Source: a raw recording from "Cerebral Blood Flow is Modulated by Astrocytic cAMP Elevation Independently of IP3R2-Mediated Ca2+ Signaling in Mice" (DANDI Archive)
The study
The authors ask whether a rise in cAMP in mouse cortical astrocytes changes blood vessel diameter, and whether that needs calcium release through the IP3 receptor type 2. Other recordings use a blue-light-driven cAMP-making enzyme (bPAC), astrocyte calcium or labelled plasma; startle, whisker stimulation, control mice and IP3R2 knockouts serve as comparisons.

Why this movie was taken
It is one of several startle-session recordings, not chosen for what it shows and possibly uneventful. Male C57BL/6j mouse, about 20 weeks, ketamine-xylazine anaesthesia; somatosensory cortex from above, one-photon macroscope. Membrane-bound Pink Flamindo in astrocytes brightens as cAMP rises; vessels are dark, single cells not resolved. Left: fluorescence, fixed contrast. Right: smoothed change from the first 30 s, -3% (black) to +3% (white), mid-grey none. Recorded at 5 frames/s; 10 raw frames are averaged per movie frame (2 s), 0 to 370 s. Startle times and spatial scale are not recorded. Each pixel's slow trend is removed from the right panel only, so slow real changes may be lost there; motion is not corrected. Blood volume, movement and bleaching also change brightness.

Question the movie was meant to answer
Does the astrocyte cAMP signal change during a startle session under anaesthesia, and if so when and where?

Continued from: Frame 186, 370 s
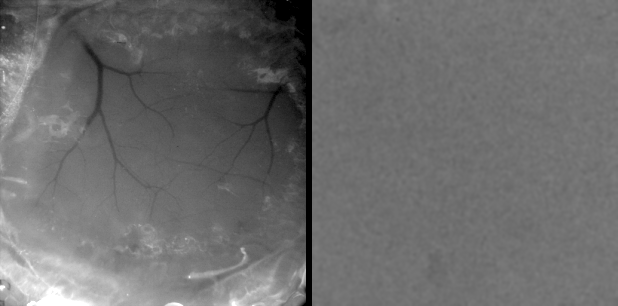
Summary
Astrocytes tile the cortex and wrap its vessels, and noradrenaline can raise their cAMP through beta-adrenergic receptors. In awake mice one study found that this needed prolonged noradrenergic drive and peaked after about 33 s, while an air-puff startle raised calcium but not detectable cAMP (PMC6981284). Xylazine probably quiets the locus coeruleus neurons that supply the noradrenaline.

No lasting rise is visible here. Brightness swings within about ±0.5%: up at 30 to 36 s, down at 52 to 90 s, up briefly at 158 s, on a plateau at 172 to 186 s, down by 194 s, and up at 218 and 276 to 280 s. It then stays mostly below baseline after 302 s and ends near -0.4%. Most of this is shared by cortex and rim, often within 2 s and without a front, so shared illumination drift is likelier than cAMP production and breakdown. At 158 and 278 s, however, cortex clearly exceeds the brightest rim, which points to an added, probably blood-related change.

The surface vessels do not visibly change calibre or position. The larger tree repeatedly brightens by 0.1 to 0.2% against its surroundings, most strongly near 36, 48, 278, 284 and 338 s, and the smaller tree follows more weakly. Less haemoglobin in the light path is the likeliest reading.

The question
The movie answers only partly: it shows no detectable, sustained astrocyte cAMP rise in any cortical region, but it cannot exclude a response. The best candidates, at 30, 158, 172 to 186, 218 and 276 to 280 s, all fade. The rim shares nearly all of the plateau and the 218 s rise, about two thirds of the 30 s rise, but only half or less of those at 158 and 278 s. The frames at 96 and 188 s sit near baseline, 276 s shows a broad brightening stronger in cortex, and 370 s shows broad dimming. Two other mice in startle sessions under the same anaesthesia show broad fluctuations of similar size, so swings like these are not distinctive.

Without startle times, no swing can be tied to a stimulus or called a failed response. Trend removal could hide slow cAMP changes, and a small signal could be buried in shared fluctuation. Suppression of noradrenergic drive by the anaesthetic fits but is untested, and startle may be too brief to raise astrocyte cAMP anyway.

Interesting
1. Both vessel trees brighten together in the change map, strongly in the larger and weakly in the smaller, sometimes for a single 2 s frame (158, 338 s) and sometimes for 10 to 20 s (28 to 48, 282 to 298 s). The vessels do not shift at these moments, and the trace also appears in dim fields. Confidence is high that it is real and moderate that haemoglobin causes it; slight narrowing, filling, oxygenation and a small focus change are not separated. Labelled plasma, haemoglobin reflectance and recordings of breathing and blood pressure would help.

2. The brightest rim changes less than cortex at 158, 240, 278 and 298 s, and at 232 s cortex dims while it does not. Cortical blood-volume or cAMP changes probably ride on a shared shift. Confidence is high in the difference and low in a cAMP part. Regressing out the rim signal and a cAMP-insensitive sensor would test this.

3. In the raw fluorescence, cortex loses about 4% of its brightness by 96 s and 9% by the end, and the rim loses as much. Bleaching is therefore the likeliest cause; a slow fall in astrocyte cAMP as anaesthesia deepens is not needed. Confidence in the dimming is high, and in a cAMP part very low. Intermittent illumination and the insensitive sensor would distinguish them.

